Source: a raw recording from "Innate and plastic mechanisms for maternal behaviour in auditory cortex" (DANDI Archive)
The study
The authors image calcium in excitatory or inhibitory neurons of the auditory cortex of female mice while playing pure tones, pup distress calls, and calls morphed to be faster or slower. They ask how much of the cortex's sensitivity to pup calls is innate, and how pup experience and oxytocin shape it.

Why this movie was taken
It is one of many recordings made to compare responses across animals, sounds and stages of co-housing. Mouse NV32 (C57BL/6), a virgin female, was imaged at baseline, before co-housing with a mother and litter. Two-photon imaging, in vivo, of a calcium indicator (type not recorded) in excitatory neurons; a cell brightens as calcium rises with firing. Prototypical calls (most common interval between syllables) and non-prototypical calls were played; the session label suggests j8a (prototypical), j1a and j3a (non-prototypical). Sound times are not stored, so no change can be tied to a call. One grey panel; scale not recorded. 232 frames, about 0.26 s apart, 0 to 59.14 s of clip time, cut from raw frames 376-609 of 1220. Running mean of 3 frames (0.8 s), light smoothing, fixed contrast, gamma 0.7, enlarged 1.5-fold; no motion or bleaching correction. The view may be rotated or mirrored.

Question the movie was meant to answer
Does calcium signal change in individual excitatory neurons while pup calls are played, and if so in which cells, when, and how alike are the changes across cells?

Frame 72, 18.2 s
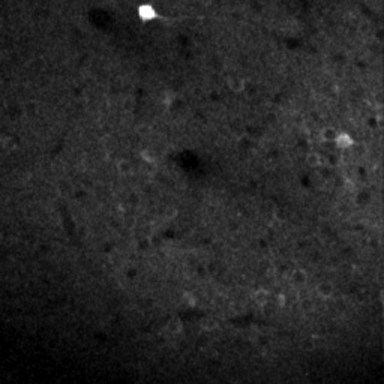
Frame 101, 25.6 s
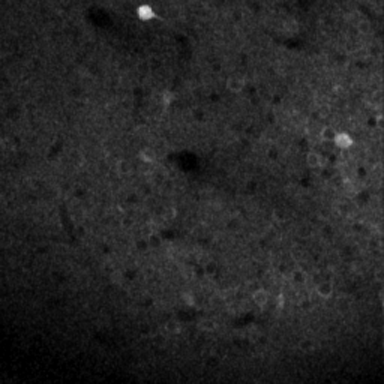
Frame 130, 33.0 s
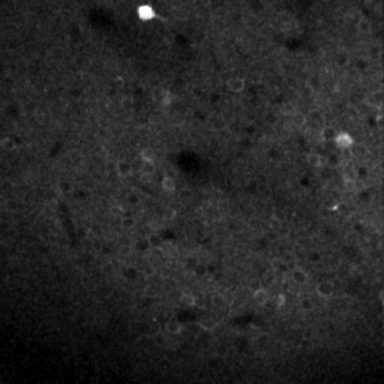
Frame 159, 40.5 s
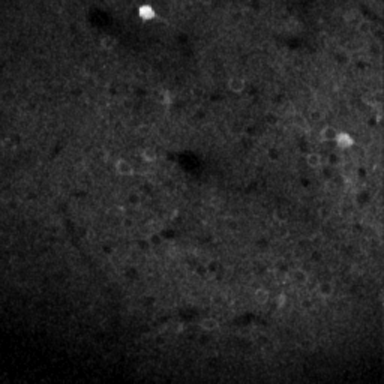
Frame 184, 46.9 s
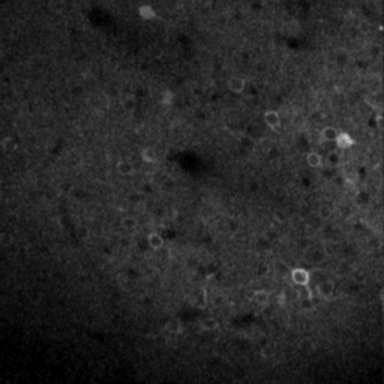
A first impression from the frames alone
A widespread set of dendritic segments flashes twice, about 40 s apart, with no rise in the soma it surrounds. The frames show separate segments brightening together near 16.6-17.2 s and again near 56.6-57.3 s, at much the same places and for about a second. Neighbouring rings keep their outlines during the rise. The segments lie on several sides of the filled soma, and the curved one seems to reach it, so they may be its own tree. The soma stays level. It is known that dendritic spikes or back-propagating spikes can fill a tree with calcium, and that an overloaded indicator can fail to report more. I infer three options: a saturated or unhealthy soma on a still-active tree, dendrites of a cell outside the plane, or a dendritic event that does not reach the soma. The third is the most novel but least supported.

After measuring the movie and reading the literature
Flashing branches beside a bright neuron probably aren't its own
Seven thin nerve-cell branch pieces around a bright neuron in mouse hearing cortex flash together twice while that neuron stays level, but in a second recording of the same spot none of the seven clearly brightens when the neuron itself fires, so they probably belong to another cell just outside the imaged plane.

The owner of the flashing branches could not be traced: there is no depth stack or full raw recording. One test also points the other way: lines through the segments converge nearer the filled soma than my candidate owner, though with wide spread.

What is seen is solid. Seven dendritic pieces around a bright, nucleus-filled neuron rise 22-68% together at frames 67-68 and again at 223, each above 500 of 500 random placements at both events. The event maps share 300 of 364 pixels, against 8 by chance. The soma changes -7.3% and +2.7%, inside its quiet range of -8.1 to +7.0%. The plane match is ordinary at both events, and larger movements do not light the set. The 3-frame running mean blurs timing but cannot create fixed shapes twice; the excerpt limits the count to two events in one clip.

A second recording of the same field (rec_15980853, aligned medians r = 0.98) tests ownership. There the filled neuron rises 57% and 42%, so it is neither saturated nor silent, and processes joined to it light up. In those two events 0 of 7 flash segments exceed z 3. In reverse, 6 of 8 pieces of the neuron's own tree stay below z 3 in both flashes, including its two proximal branches (0.4-4.9%), which rise 41-44% when it fires. The cell and the flash set thus dissociate both ways, in two events each.

Measurements against this: 2 of 8 own-tree pieces do rise in the flashes (9-20%). They lie beside flash segments, so crossing or spill-over is likely but not shown. The curved piece and upper bead rise about 10% with the soma's larger event (z 2.0 and 1.7). The soma's own two events show rather different branches (map correlation 0.23). The distant lower piece rises 22% then 68%, unlike the rest, which leaves room for a second source.

I infer another neuron outside the plane (about 0.82). A blurred patch 23 px from the filled soma rises 17.7% and 16.8% with the flashes (1 and 0 of 500 random placements match) and may be its soma; that is untested. This is the reader's second option. Its novel option, a dendritic event that does not reach the soma, falls to about 0.05. What drives the flashes is unknown.

The source paper could not be opened; the record does not mention dendrites. Nearest is PMC5823956: two-photon planes mix signals from neurites and somata above and below. Nothing is new in kind; the clip is a tidy example of why branches are traced to their soma before being assigned (PMC9233502).

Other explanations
1. Saturated or unhealthy filled soma on its own active tree: about 0.03. For: bright, nucleus filled. Against: it rises 57% and 42% in 2 of 2 events in the companion from a similar baseline; not clipped.
2. Dendritic event in the filled cell that does not reach its soma: about 0.06. For: segments surround it; line fits converge near it; 2 of 8 own-tree pieces rise. Against: its proximal branches stay flat in both flashes, and 0 of 7 segments clearly follow its own firing.
3. Two or more out-of-plane cells or axons firing together: about 0.08. For: the distant piece (287,234) rises 22% then 68%, unlike the others; the patch is not proved to be a soma. Against: the other 6 rise at both events by similar amounts with one time course.
4. Depth change, motion, averaging or splice: about 0.01. Against: plane match ordinary at both events; soma and most nearby structures steady; bigger excursions do not light the set.

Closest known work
Nearest: PMC5823956 (FISSA; passages opened). It states that the long axial point spread mixes signals from neurites and somata above and below the plane into a cell's region. Same: another cell's processes active beside an in-plane soma. Differs: a decontamination method. What is left as new: only this particular example; nothing in kind.
PMC6974354 (V1 layer 5; passages opened): tuft branches highly correlated; most compartment-specific events are proximal ones lost distally. Differs: semi-simultaneous imaging of identified compartments, layer 5.
PMC9233502 (auditory cortex layer 2/3 dendrites; passages opened): dendrites were followed to their soma; branches of one neuron typically similar. Differs: ownership traced.
PMC6664352 (review; passages opened): somatic firing correlates considerably with calcium in basal dendrites and proximal trunk of layer 5 cells.
PMC8815790 (TUnCaT; abstract only): adjacent sources cause false transients.

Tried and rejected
Soma clipping or saturation (rejected: maximum 210; rises 57% and 42% in companion). Focus or drift (rejected: plane match, registered traces, larger excursions). Hidden small somatic rise: local re-registration shows dips at frames 68-70 and, at event 2, at most a few percent; a small rise within the -8 to +7% null cannot be excluded. Line convergence to find the owner: came out nearer the filled soma, with wide spread. Rough count of co-active parts in other movies does not separate dendrites from active somata and is not used. Averaging: the clip is a single-plane excerpt with a 3-frame running mean and gamma; this blurs onset order and duration and makes dF/F approximate, but cannot create seven fixed shapes twice. The excerpt (232 of 1220 frames) limits the event count to 2.

